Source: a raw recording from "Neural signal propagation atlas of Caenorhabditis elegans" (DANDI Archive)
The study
The authors activate single head neurons of immobilized, awake C. elegans with light while imaging calcium across the head, to measure how activity passes between neurons and compare this with the anatomical wiring.

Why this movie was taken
It is an unselected excerpt from one of many recordings made for the atlas, and may be uneventful. The animal is a young adult, wild-type background (AML462, worm 92). Neurons express nuclear GCaMP6s (brighter when calcium is higher) and the light-activated actuator GUR-3/PRDX-2. Left: fluorescence; small spots are neuronal nuclei. Right: change from the first 7 s, orange up, blue down, saturating at ±100%, each frame averaged with the one before. A drawn ring marks the laser's aim from 3 s before a pulse and is red during it. Two-photon pulses: 7.3 to 7.8 s at URXL (76% from left, 45% from top of each panel) and 42.9 to 43.4 s at an unidentified neuron (51%, 43%). Each frame is a maximum projection of about 25 planes, 2 per second, for 59 s, so depth is lost and nuclei can overlap. Motion and bleaching are uncorrected; movement gives paired orange and blue edges, and a flash only during a pulse may be laser artefact. Scale not recorded; the view may be rotated or mirrored.

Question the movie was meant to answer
Does calcium change in the targeted neuron or in other neurons around each pulse, and if so where, when and in which direction?

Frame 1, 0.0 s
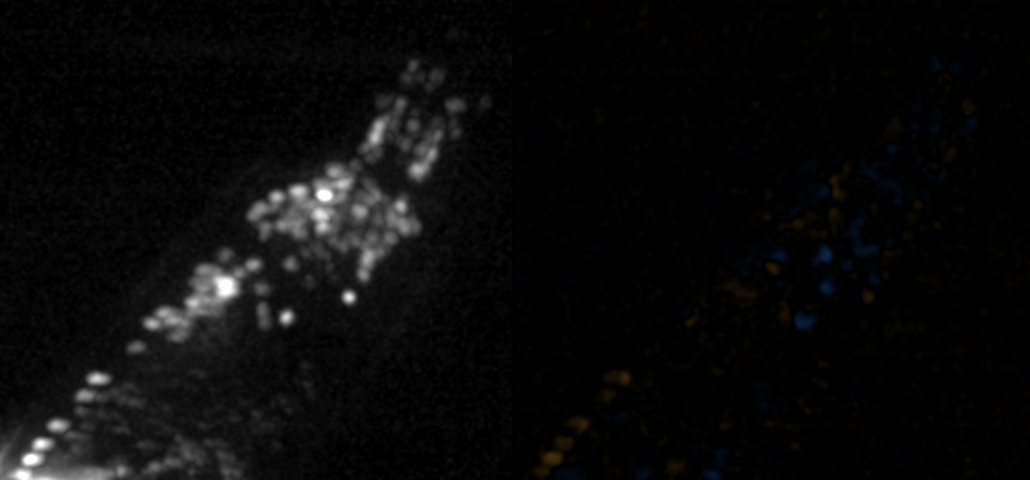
The head nervous system of this immobilized, awake worm is at rest before stimulation, with only weak spontaneous fluctuations. Nuclear GCaMP6s resolves it as separate neurons: an anterior group toward the nose, a gap where the nerve ring neuropil probably lies, the dense lateral and ventral ganglia, then a cluster that is probably the retrovesicular ganglion, leading into a single file of ventral cord motor neurons.

In other work, many of these neurons signal with graded depolarizations that open voltage-gated calcium channels, and they influence one another through chemical synapses, gap junctions and neuropeptides. Nuclear calcium follows that activity with some delay. Light on GUR-3/PRDX-2 should depolarize a chosen cell: first URXL, an oxygen sensor at the edge of the main ganglion, probably dorsal, and later an unidentified neuron near the opposite edge. Any calcium change elsewhere would suggest that the signal had spread.

For now most nuclei sit close to their 7 s average. A few behind the main ganglion, including one bright isolated nucleus, are slightly below it, perhaps because their calcium has yet to rise. The ventral cord nuclei are slightly above it, which could be real activity, early bleaching or small movement. Brightness differences between nuclei may reflect expression as much as calcium.

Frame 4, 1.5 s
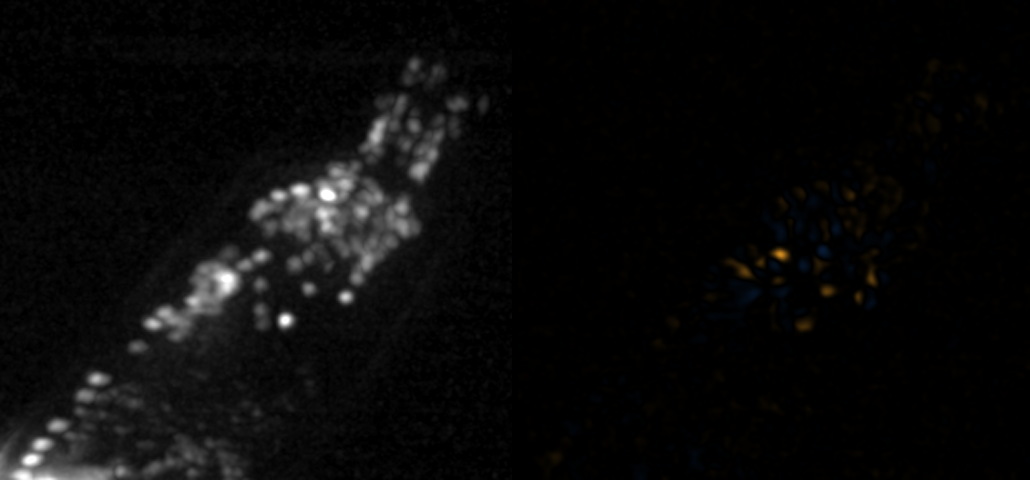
The main ganglion and the tissue behind it shift together by 1.5 s, most likely because a muscle under them contracted, and there is no clear wave of neuronal activity. Nuclei there and in the probable retrovesicular ganglion develop paired gains and losses along their edges as they change position, while the anterior group and ventral cord barely move. A pharyngeal pump or a residual body-wall twitch could do this, since immobilization does not stop muscle in an awake animal; the frames cannot tell which.

The bright isolated nucleus brightened within the first half second and stayed bright, while its isolated neighbour dimmed and then partly recovered. Opposite calcium changes are possible, but so abrupt a change may equally reflect nuclei shifting between imaging planes. The ventral cord motor neurons' early excess has faded to near average, so it was brief, though calcium, movement and early bleaching remain possible causes. No neuron has been stimulated yet, so this is the background against which the URXL response must be judged.

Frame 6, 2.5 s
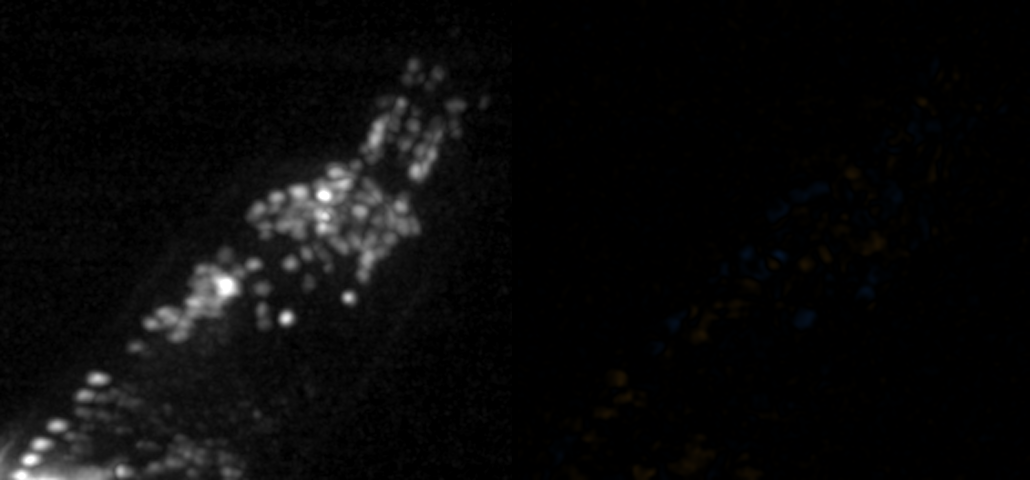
The displaced tissue behind the main ganglion springs back, which favours a brief muscle contraction over neuronal activity as the cause. By 2.0 s the nuclei there and beside the probable retrovesicular ganglion have returned together, and they hold those positions at 2.5 s. The change map clears one frame later because each frame is averaged with the one before. Nuclear GCaMP6s usually takes seconds to decay, so calcium could hardly reverse across so many cells this fast. The pharyngeal terminal bulb lies in roughly this region, so a pump is a reasonable guess, although a body-wall twitch remains possible.

A dim nucleus among the isolated ones, which had doubled while the tissue was displaced, falls back to its earlier level, and the brightest isolated one dips and partly recovers. Both changes look more like movement in depth than calcium. The remaining differences, including a slight excess in the ventral cord, are too weak to call activity.

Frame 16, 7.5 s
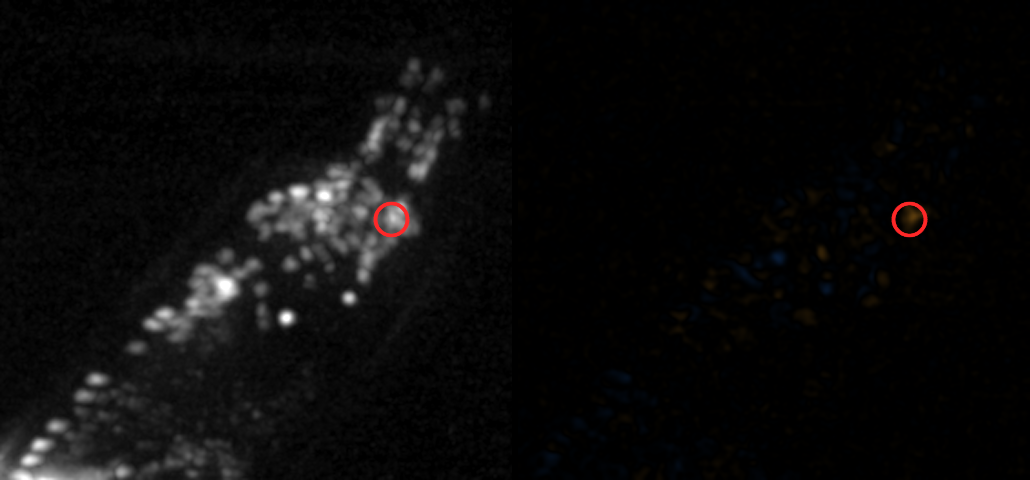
URXL is now being driven. About 0.2 s into the pulse, the targeted spot at the edge of the main ganglion has brightened above its baseline, after staying flat through the 3 s before. In other work, light acting on GUR-3 with PRDX-2 depolarizes neurons and raises calcium, so this may be the start of URXL's response. Nuclear calcium lags behind the membrane, however, so such an early rise could also be light from the laser itself. Persistence after the pulse would favour calcium; an immediate drop would favour artefact.

No other neuron responds clearly yet. Around 5.0 s the tissue behind the main ganglion shifted again, giving paired gains and losses at nuclear edges that had largely cleared by 6.0 s. This resembles the earlier twitch and preceded the pulse, so URXL did not cause it. The ventral cord motor neurons are now faintly below average, probably from bleaching or slight movement rather than inhibition.

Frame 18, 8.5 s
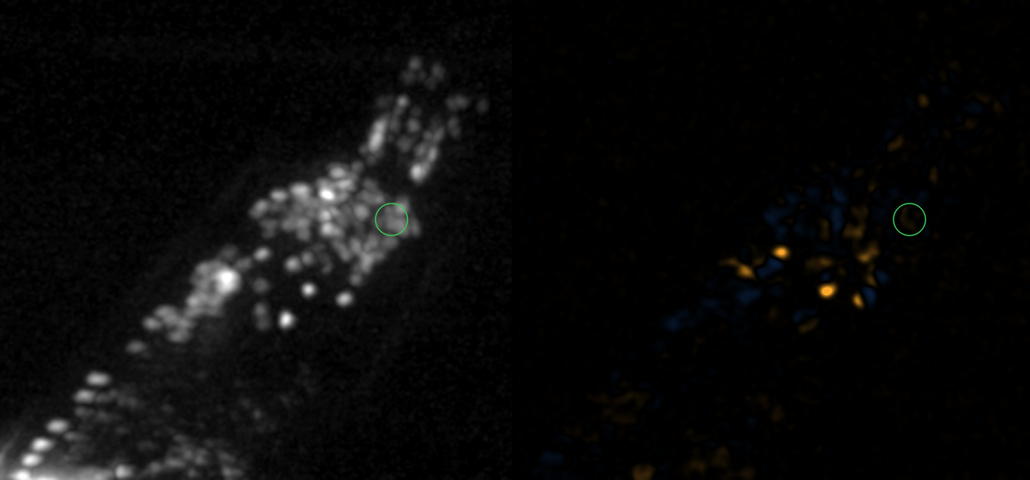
URXL has not yet shown a sustained calcium response. The targeted spot had already lost most of its pulse-time brightness by 8.0 s, just after the laser stopped, and was near baseline by 8.5 s; its lingering excess on the change map at 8.0 s came from frame averaging. Nuclear GCaMP6s should fade over seconds, so the flash was most likely laser artefact. A small or delayed calcium rise remains possible.

Between 8.0 and 8.5 s the main ganglion and the tissue behind it moved again, probably through another muscle twitch or pharyngeal pump. Nuclei there and beside the probable retrovesicular ganglion changed position together. The dim isolated nucleus that brightened during the earlier displacement now does so again, nearly fourfold, again suggesting movement between focal depths, although calcium cannot be excluded. The twitch follows the pulse, but similar ones preceded stimulation, so this timing alone does not show that URXL triggered it. No propagated neuronal response is identifiable yet.

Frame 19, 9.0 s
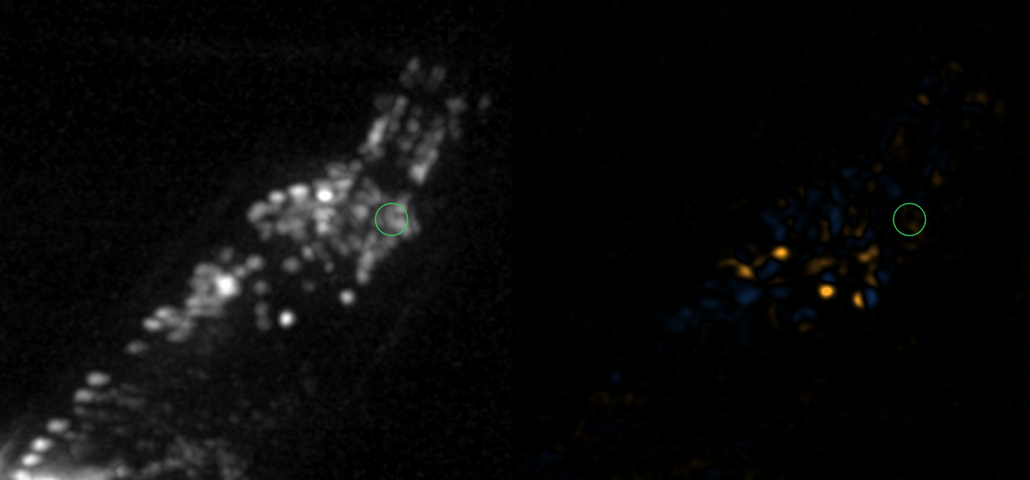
URXL's first calcium rise may be starting, while the twitch that disturbed the tissue around it ends. The part of the targeted area next to its outer neighbour is about a quarter above baseline at 9.0 s, a little over 1 s after the pulse and well beyond its earlier fluctuations. It looks only faint on the change map because that averages in the previous frame. The gain is off-centre and one frame old, so it needs to persist before it counts as a response to GUR-3/PRDX-2.

The displaced tissue behind the main ganglion relaxes back within half a second, as in the earlier twitches, so a brief muscle contraction still explains that movement better than signal spreading from URXL. The large bright nucleus of the probable retrovesicular ganglion and a smaller one beside it shift together, while the motor neurons farther down the cord barely move.

The isolated nucleus that had brightened sharply is dim again by 9.0 s. Nuclear GCaMP6s rarely loses so much signal in half a second, which strengthens the case that this neuron moved between focal depths rather than fired. It still appears raised on the map only because of the averaging. No other neuron shows a convincing response.

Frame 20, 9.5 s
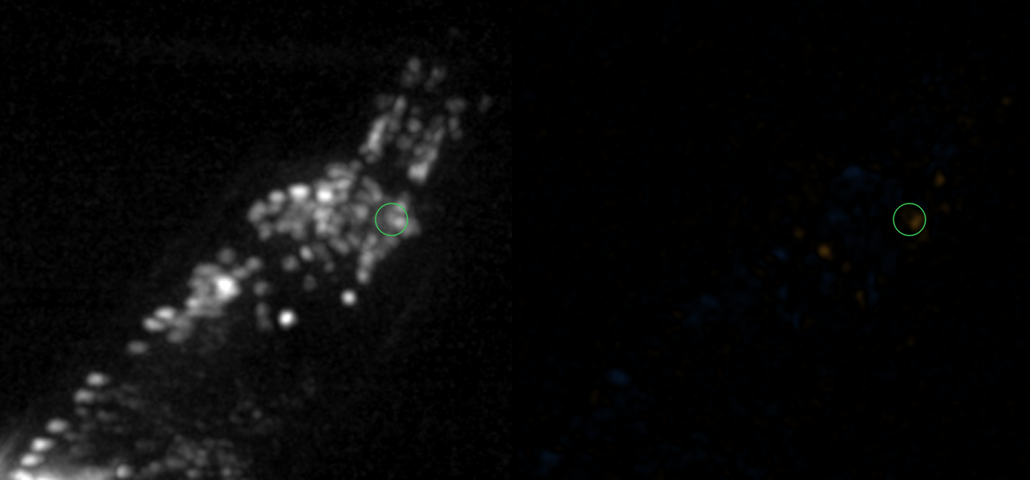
URXL is probably starting a calcium rise. As the surrounding tissue settles, the excess in the targeted spot does not clear with the movement pattern but grows, reaching more than half above baseline in part of the spot about 2 s after the pulse, without an obvious paired loss. This fits gradual depolarization through GUR-3/PRDX-2 followed by lagging nuclear calcium. The gain is strongest off-centre in the ring, toward an overlapping neighbour, and the middle of the ring has gained only about a fifth, so that neighbour may contribute or even lead.

Elsewhere, the paired gains and losses have almost vanished, confirming that most of the previous pattern was movement. One small nucleus just behind the main ganglion remains modestly above baseline. It could be responding to URXL, but it lies in the tissue that has just moved and needs to persist. Faint decreases across the main ganglion are too small to call inhibition.

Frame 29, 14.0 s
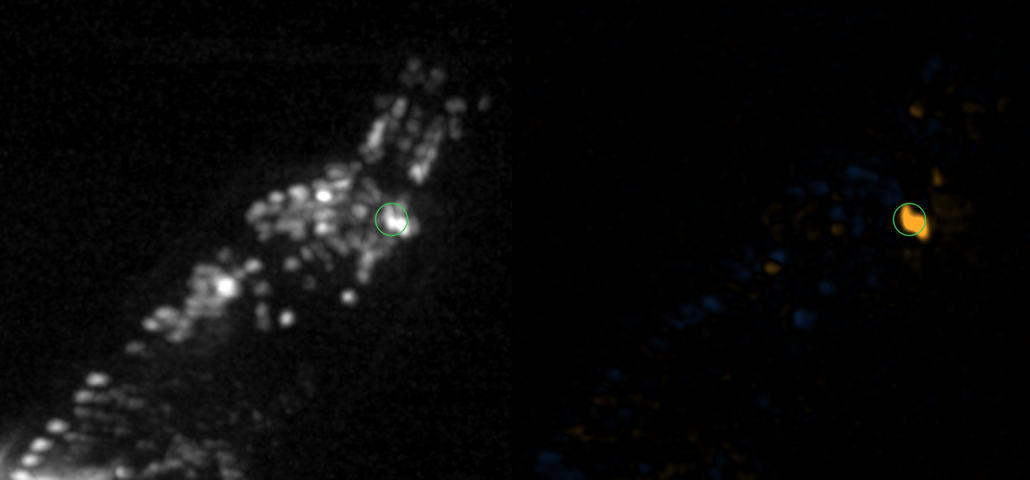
URXL is now very probably raising its calcium strongly, about 6.5 s after the pulse. The targeted area gains steadily from 9.0 s, doubles its signal by about 12 s and saturates the change map by 14.0 s. A rise this long after the laser stopped cannot be artefact, and it has no paired loss. GUR-3/PRDX-2 signalling probably outlasts the light, with calcium entry building during prolonged depolarization and the nucleus lagging; URX also gives a tonic, non-adapting response to high oxygen through L-type calcium channels (PMC4440410).

The bright area has two lobes, and the one extending beyond the ring joins late: it stays near baseline until 11.5 s, then doubles within about a second. An overlapping neighbour is therefore probably active too, through coupling or stray light, and its entry accounts for much of the apparent steepening around 12 s.

One anterior nucleus rises modestly from 12.5 s and persists, making it a tentative follower. The small nucleus I flagged at 9.5 s had returned to baseline by 11.0 s. The brightest isolated nucleus alternately dims and recovers, which favours movement over inhibition.

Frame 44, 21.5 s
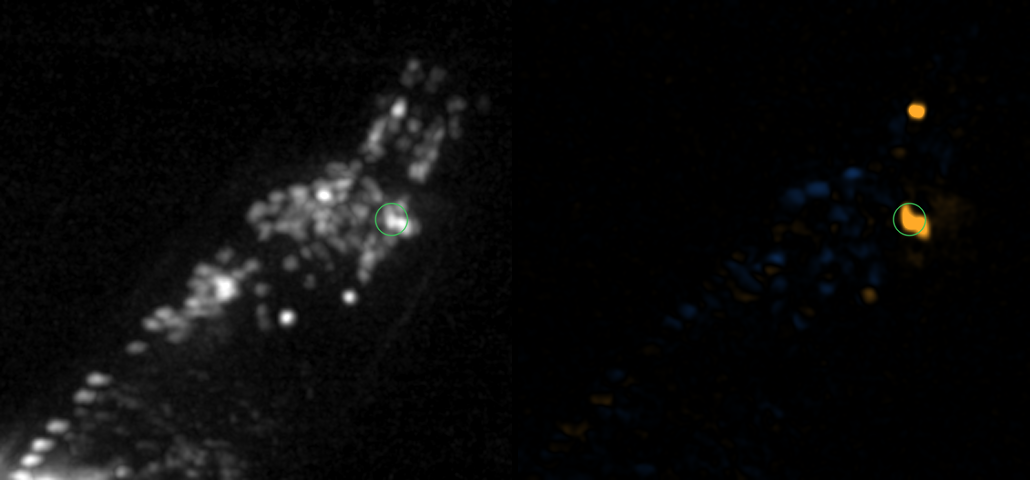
A single anterior neuron, the tentative follower from 14.0 s, now undergoes a strong, sustained calcium rise. Its signal climbs through 15.0 and 16.5 s and saturates the change map by about 18 s, roughly 10 s after the pulse, then goes on to about three times baseline while its neighbours stay near theirs. A rise this steady and compact, without a paired loss, is calcium rather than movement. Its half-rise comes several seconds after URXL's, so slow transmission through synapses, gap junctions or neuropeptides is plausible, but a single trial cannot exclude spontaneous activity.

URXL stays high 14 s after the laser stopped, which fits prolonged depolarization, although the targeted nucleus is starting to ease beneath the saturated map. The faint haze around it is probably scattered light.

Three nuclei along the opposite edge of the main ganglion have fallen by roughly a quarter to two fifths. Bleaching cannot explain that, since most nuclei have lost only a few percent, nor can the slight drift. Two began falling after the pulse, so inhibition or reduced drive is possible; the most anterior was already falling before it. One isolated nucleus behind the ganglion gains modestly but inconsistently, so it is not yet a convincing responder.

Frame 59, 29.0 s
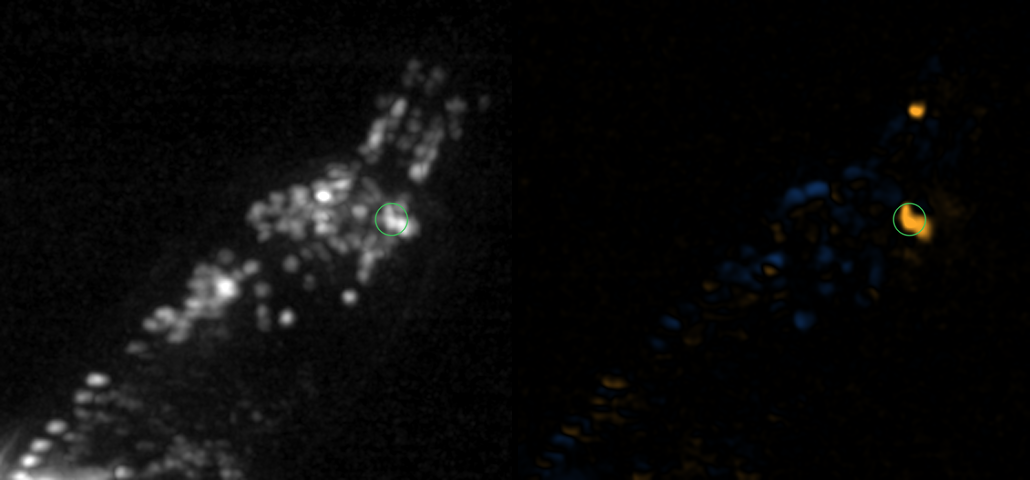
URXL and its anterior follower remain active about 21 s after the pulse, but their calcium is starting to subside. URXL's targeted nucleus has come down from nearly three times its baseline to about twice, although the map still saturates over much of the area, and the lobe beside it stays high. The follower peaks later, around 21 to 24 s, and has only just begun to ease. This fits GUR-3/PRDX-2 drive waning as calcium is pumped out. The follower's sharp drop at 29.0 s itself is too abrupt for nuclear calcium and probably comes from movement in depth. The later peak is what a downstream neuron would show, but does not prove coupling.

Two adjacent nuclei on the opposite edge of the main ganglion sink to about two fifths below baseline and stay there. Such a local, gradual fall could be reduced activity or inhibition; it is too large for bleaching, which leaves most nuclei nearly unchanged, and for the slight drift.

The two bright isolated nuclei dim together at 24.0 s, recover and dim again at 29.0 s. Movement through focal depth explains this better than calcium, so the modest gain I noted in one of them at 21.5 s was probably not a response.

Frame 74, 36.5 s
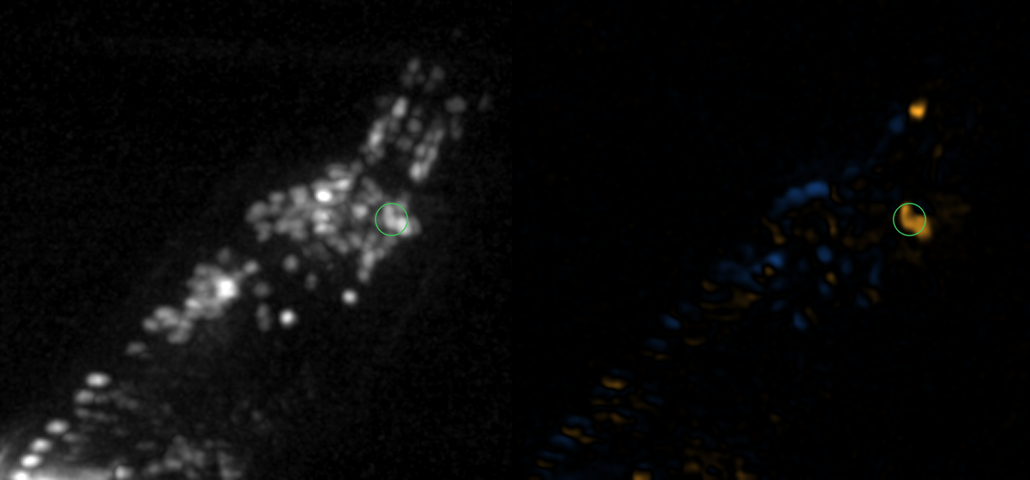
URXL is now winding down slowly, about 29 s after its pulse. Its core, saturated on the change map at 29.0 s, weakens gradually until most of it is below saturation by 36.5 s, and the targeted nucleus has lost more than half its peak gain, yet it remains well above baseline. A decline over many seconds, without a matching displacement, fits falling calcium entry with continued clearance better than an abrupt end to excitation; bleaching adds little, since most nuclei barely dim.

The anterior follower regains its level within half a second of the dip at 29.0 s, which marks that dip as movement, and then declines steadily to somewhat over half its peak gain by 36.5 s. Saturation on the map hides the first part of this fall. It rose and peaked later than URXL and is fading later too, as a downstream neuron might, though independent activity remains possible.

A small nucleus beside the follower dims by about a fifth and stays low, as do the adjacent nuclei on the opposite edge of the main ganglion. In contrast, a nucleus in the middle of the ganglion that had been sinking since before the first pulse is nearly back at baseline, so slow changes also occur without stimulation. The network will not be at rest if URXL stays raised until the second pulse.

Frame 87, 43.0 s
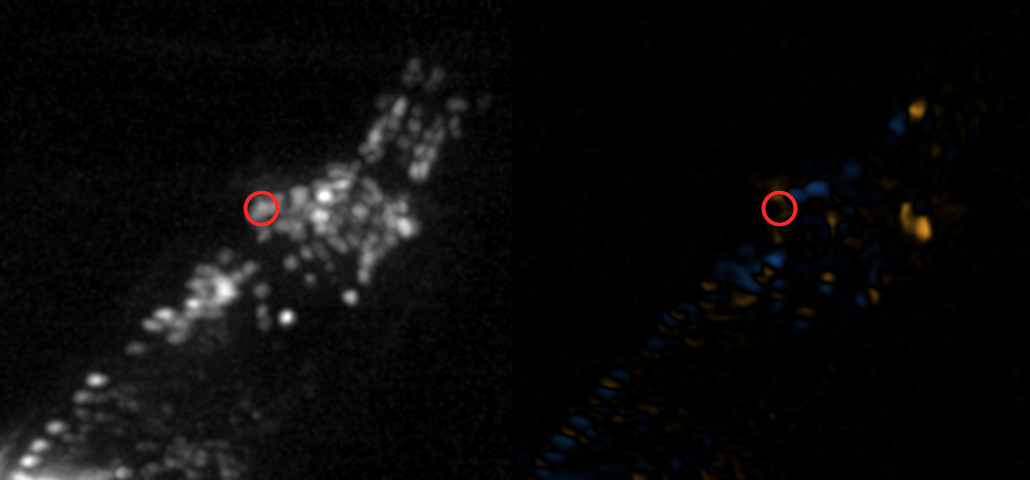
The second pulse has just begun while the first response is still subsiding. About 0.1 s into the light, the unidentified neuron at the end of the main ganglion brightens, with faint haze beyond its nucleus, after no sustained rise in the preceding 3 s. Nuclear calcium has scarcely had time to respond and the haze suggests scattered laser light, so this resembles URXL's initial flash. As URXL's rise became visible only more than a second after its pulse and took seconds to build, an early absence of response here would not be decisive.

URXL's targeted part continues to fade, while the lobe just outside the earlier ring remains stronger, at about twice its baseline. Their separate decay favours two neighbouring active neurons, though a slight shift could redistribute the signal. The anterior follower has kept declining through this interval and is now less than half its peak gain above baseline, probably as its own calcium entry wanes.

The adjacent nuclei beside the new target were already below baseline, so this pulse did not cause their decrease. No spread from it is identifiable yet.

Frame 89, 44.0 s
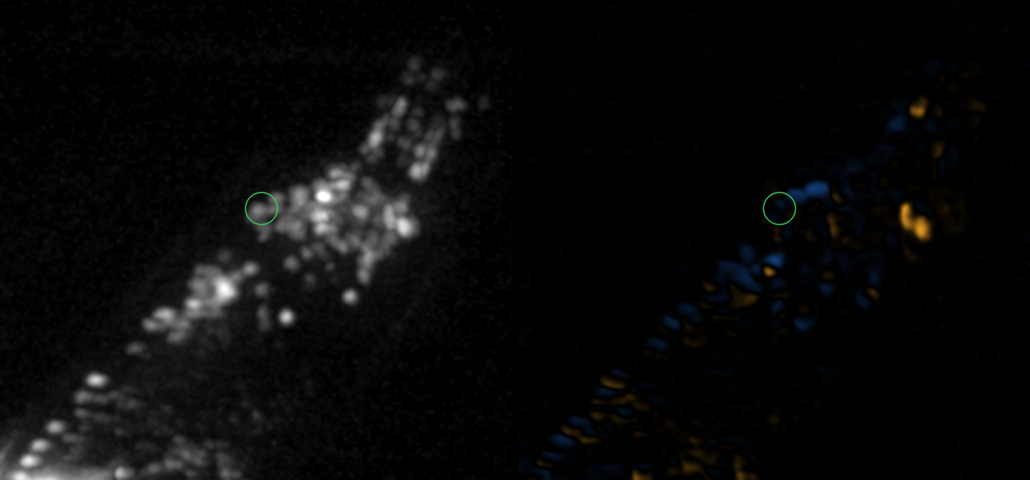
The second target has not yet shown a calcium response. Its brightening has largely gone by 43.5 s, just after the laser stopped, and by 44.0 s the nucleus is at or slightly below baseline; the excess still mapped at 43.5 s came from frame averaging. GCaMP6s bound to calcium should fade more slowly, so the flash was most likely laser artefact. URXL was equally quiet at this stage, so a delayed response remains possible.

The two active lobes at URXL both strengthen slightly and separate more clearly. Nuclei near the probable retrovesicular ganglion shift and the brightest isolated neuron dims at the same time, so movement explains this better than renewed excitation.

The anterior follower stays moderately raised. A faint gain in another anterior nucleus is too brief to call propagation, and the nuclei beside the target remain reduced, as before the pulse.

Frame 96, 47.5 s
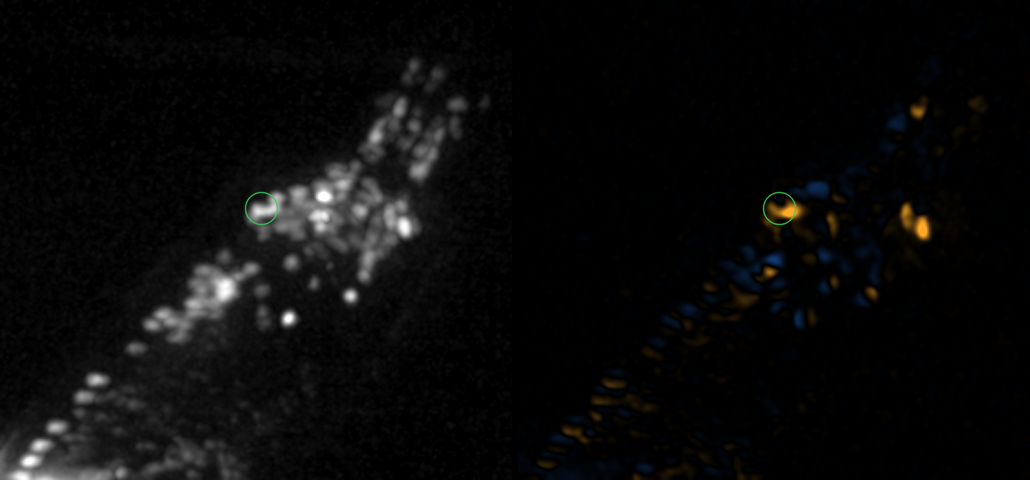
The second target is now very probably raising its calcium, in a delayed response like URXL's. Its nucleus stays near or slightly below baseline until a faint gain at about 45.0 s, then strengthens steadily from 46.0 s and approaches saturation by 47.5 s, about 4 s after the laser stopped. Brief tissue shifts occur behind the ganglion meanwhile, but this steady gain has no comparable paired loss, so calcium entry during prolonged GUR-3/PRDX-2 depolarization is the likelier cause. The delay is much like URXL's: both became visible between one and two seconds after the light and were about half risen between three and five, which suggests that slow actuator signalling or nuclear lag sets the pace in both.

The gain is strongest in one half of the ring and extends toward the main ganglion, while the other half stays slightly low. An overlapping neighbour may therefore be active too, through coupling or stray light.

No distant follower is identifiable yet. The two lobes at URXL and the anterior follower remain raised with little change, as they were before this pulse, and the nearby reduced nuclei have not fallen further.

